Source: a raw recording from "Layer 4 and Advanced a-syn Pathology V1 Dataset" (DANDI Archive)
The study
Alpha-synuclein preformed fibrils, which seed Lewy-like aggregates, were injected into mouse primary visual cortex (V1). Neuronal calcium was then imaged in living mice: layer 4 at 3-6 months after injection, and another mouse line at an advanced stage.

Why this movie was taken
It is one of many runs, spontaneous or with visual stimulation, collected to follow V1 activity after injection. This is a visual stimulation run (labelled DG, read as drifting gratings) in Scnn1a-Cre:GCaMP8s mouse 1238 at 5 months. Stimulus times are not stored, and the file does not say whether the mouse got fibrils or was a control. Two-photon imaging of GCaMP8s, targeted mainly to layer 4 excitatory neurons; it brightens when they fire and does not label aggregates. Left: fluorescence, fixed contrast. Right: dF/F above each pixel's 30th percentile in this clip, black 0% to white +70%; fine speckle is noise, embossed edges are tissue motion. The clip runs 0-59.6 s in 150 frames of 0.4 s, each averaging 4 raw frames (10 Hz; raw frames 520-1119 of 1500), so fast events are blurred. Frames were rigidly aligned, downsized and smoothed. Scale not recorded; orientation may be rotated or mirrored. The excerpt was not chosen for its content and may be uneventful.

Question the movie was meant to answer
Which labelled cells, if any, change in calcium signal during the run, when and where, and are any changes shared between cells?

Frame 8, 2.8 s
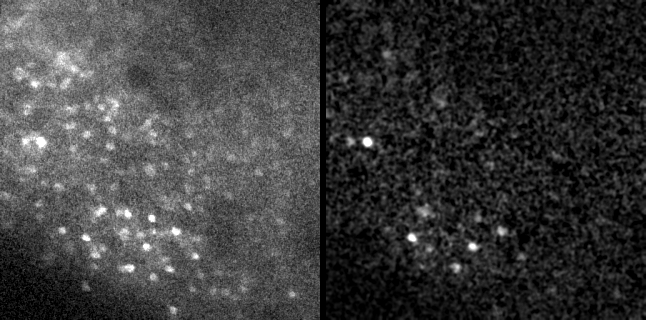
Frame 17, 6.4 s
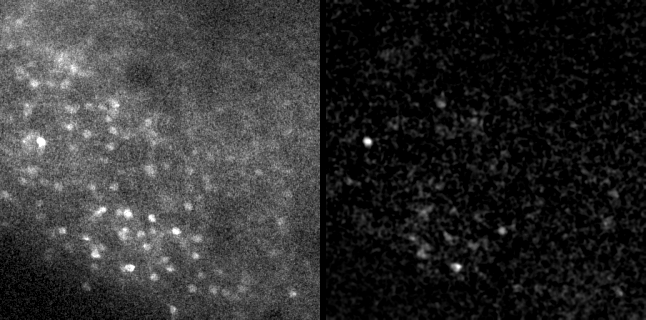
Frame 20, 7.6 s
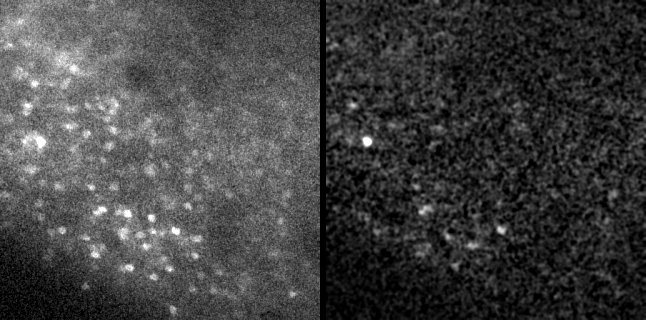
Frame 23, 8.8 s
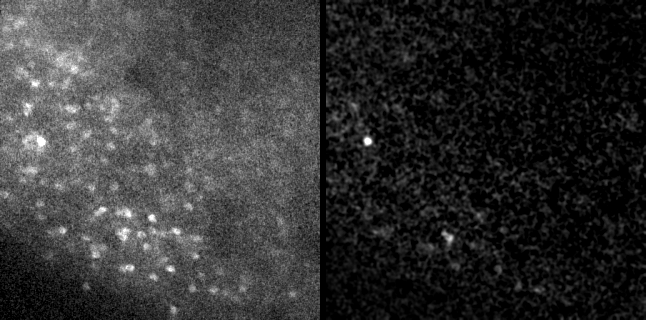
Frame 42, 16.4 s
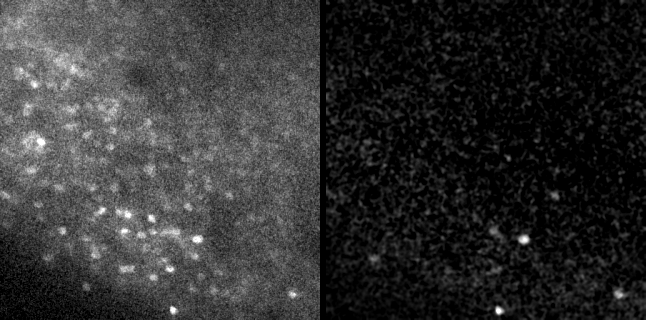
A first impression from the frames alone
One lower-cluster assembly appears to return: full at 2.8-4.8 s, again at 27.2-29.6 s, in part at 47.6 s, and faintly at 54.4 and 56.0 s. The earlier notes treat these as different active sets. Compared side by side, about six raised positions at 2.8-3.2 s match those at 28.0 s. Three of them are raised again at 47.6 s: the upper-flank, lower-edge and far-side-of-centre cells. The two cells in the failed restart at 54.4 s, and two in the weak rise at 56.0 s, also sit at member positions. Relative strengths change each time, so it is not a fixed copy. Inference: a preferred grating in a shuffled sequence could recruit co-tuned cells, or recurrent connections could recall the assembly spontaneously. The partial versions would then be incomplete ignition of the same assembly. The cluster is dense and I matched positions by eye.

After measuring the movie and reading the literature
One local group of visual-cortex cells returns once
In one minute of imaging, seven of eight neurons active together in one small patch of mouse visual cortex lit up together again about 24 seconds later, but three weaker 'returns' could not be told from chance and the cause is untested.

Stimulus and running logs, which any cause would need, do not exist for this file, and the test of the weaker returns came out against the claim. What is left is narrower than the first reader wrote: one local group of layer 4 somata returned once.

I segmented the cells, removed local neuropil and compared the lower-cluster pattern at 2.8-4.8 s with all later frames. The best match lies at 27.2-28.0 s (r=0.73 in 17 active cells, family-wise p=0.005; r=0.61, p=0.001 in all 34). Seven of eight cells return. Neuropil weight does not matter, and choosing cells without either event keeps the match (r=0.70, p=0.016). It is confined to this cluster: the 20 active cells elsewhere do not return (r about -0.25), and across the whole field nothing is significant (p=0.19). With the field and population means removed, the match drops to p=0.12, so a shared slow state may contribute.

None of the three weaker events passes: 47.6, 54.4 and 56.0 s have family-wise p of 0.90, 0.66 and 0.78. Individual member cells do rise there, clearly at 54.4 s, and that single frame matches before correction. A candidate at 12-13 s passes in 34 cells but not in 17. One 'cell' at the upper flank is two touching somata, used in different proportions.

Cells 7 and 10 rose before 2, 5 and 8 in both full events (6 of 6 pairs each), but two events are few and the second run shows no clear lead. Cells 2, 5 and 8 stay correlated outside those events; 7 and 10 do not reach significance. 'Incomplete ignition' is therefore not supported.

In the other grating run of this field the cells keep their pairwise relations (r=0.52-0.56, p<0.001) and the members cohere more than random sextets (p=0.03). That stability is general, as it survives dropping the members. A 4.0 s whole-field rhythm in both runs may be the stimulus cadence (inferred), yet cell onsets lock to it only at p=0.07.

Shared visual drive or modulation is my best guess (65%); slow state alone and recurrent recall remain open. Recurring ensembles with changing members are known in V1 layer 2/3 (PMC8376248). The record reports no analysis and hides injection status, so nothing here bears on alpha-synuclein. This is an ordinary example, worth little until logs are recovered.

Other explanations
1. Recurrent recall with 'incomplete ignition': about 15%. Needs a spontaneous run of this same field and a significant partial event; the first was not available, the second came out against it (3 of 3 weak events fail family-wise). For: cells 7,10 reach half-rise before 2,5,8 in 6 of 6 pairs in both full events. Against: only two events; cell 9 leads in the second but not clearly in the first; in the other run the cross-correlation peaks at 0 s.
2. Slow state (running, arousal) raising part of the cluster: about 20%. For: population-mean regression weakens the return (p=0.12). Against: cells outside the cluster do not follow (r about -0.25) and other lower cells are active at 18-26 and 31-41 s.
3. Motion, focus or neuropil making the 27-29 s return: <5%; shifts <=2 px, neuropil weight does not matter, effect confined to some cells. For the 56.0 s rise alone, noise about 25%.
4. Chance overlap: <3% for 27-29 s against independent shifts; not excluded for the three weak events.
5. Two fixed subsets {7,10} and {2,5,8}: only half supported. {2,5,8} cohere outside the full events (r=0.73) and in the other run (0.32, p=0.013). {7,10} do not reach significance in either (p=0.10, 0.06), and cell 7 correlates with 2,5,8 (0.43-0.57).
6. Alpha-synuclein effect: untestable, injection unknown.

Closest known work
Nearest opened: PMC8376248 (passages read), mouse V1 layer 2/3 ensembles that recur across sessions in spontaneous and grating runs, with core neurons and rotating members. Same: recurring groups with changing membership. Left as new here: only another instance, in a recording targeted to layer 4 of a fibril-study mouse, seen once.
PMC10054929 (passages read): cells with similar responses preferentially connect, layer 4 among the layers analysed. Same: a substrate for co-active V1 cells. Differs: anatomy plus tuning, no recurrence of events.
PMC8643497 (passages read): striatal fibril seeding raises whisking-related pairwise correlation in S1 layer 2/3, with controls. Differs: area, layer, no assembly recurrence.
PMC11015011 (abstract only): V1 on/off ensembles. PMC5054398 (abstract only): zebrafish tectal ensembles change from trial to trial of the same stimulus.

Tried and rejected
An 8.2 s block period: power at null level. Onset locking to 4 s: p=0.07; pattern-change locking: none. Distance as cause of correlation: r=-0.03. 'Incomplete ignition' and a fixed {7,10} subset: not supported. Template match in the second run (max r 0.74, p=0.03, before any global regression) is weak and not claimed as a replay. Over all 147 ROIs the best later match is 9.2 s (r=0.30), not 27-29 s (0.10), as most ROIs are quiet and slow residual signal dominates (my reading). First run of the all-movies test crashed, rerun as a check.
PROCESSING: rigid alignment, resizing and smoothing cannot place seven separate somata on again 24 s later, but they merge touching cells, as at the upper flank. Averaging 4 raw frames hides the order within 0.4 s and prolongs brief events. The 60 s excerpt gives only one return and a reference event near its start; the choice of region and event came from the first reader. The shift null breaks shared drive, so it cannot tell causes apart.

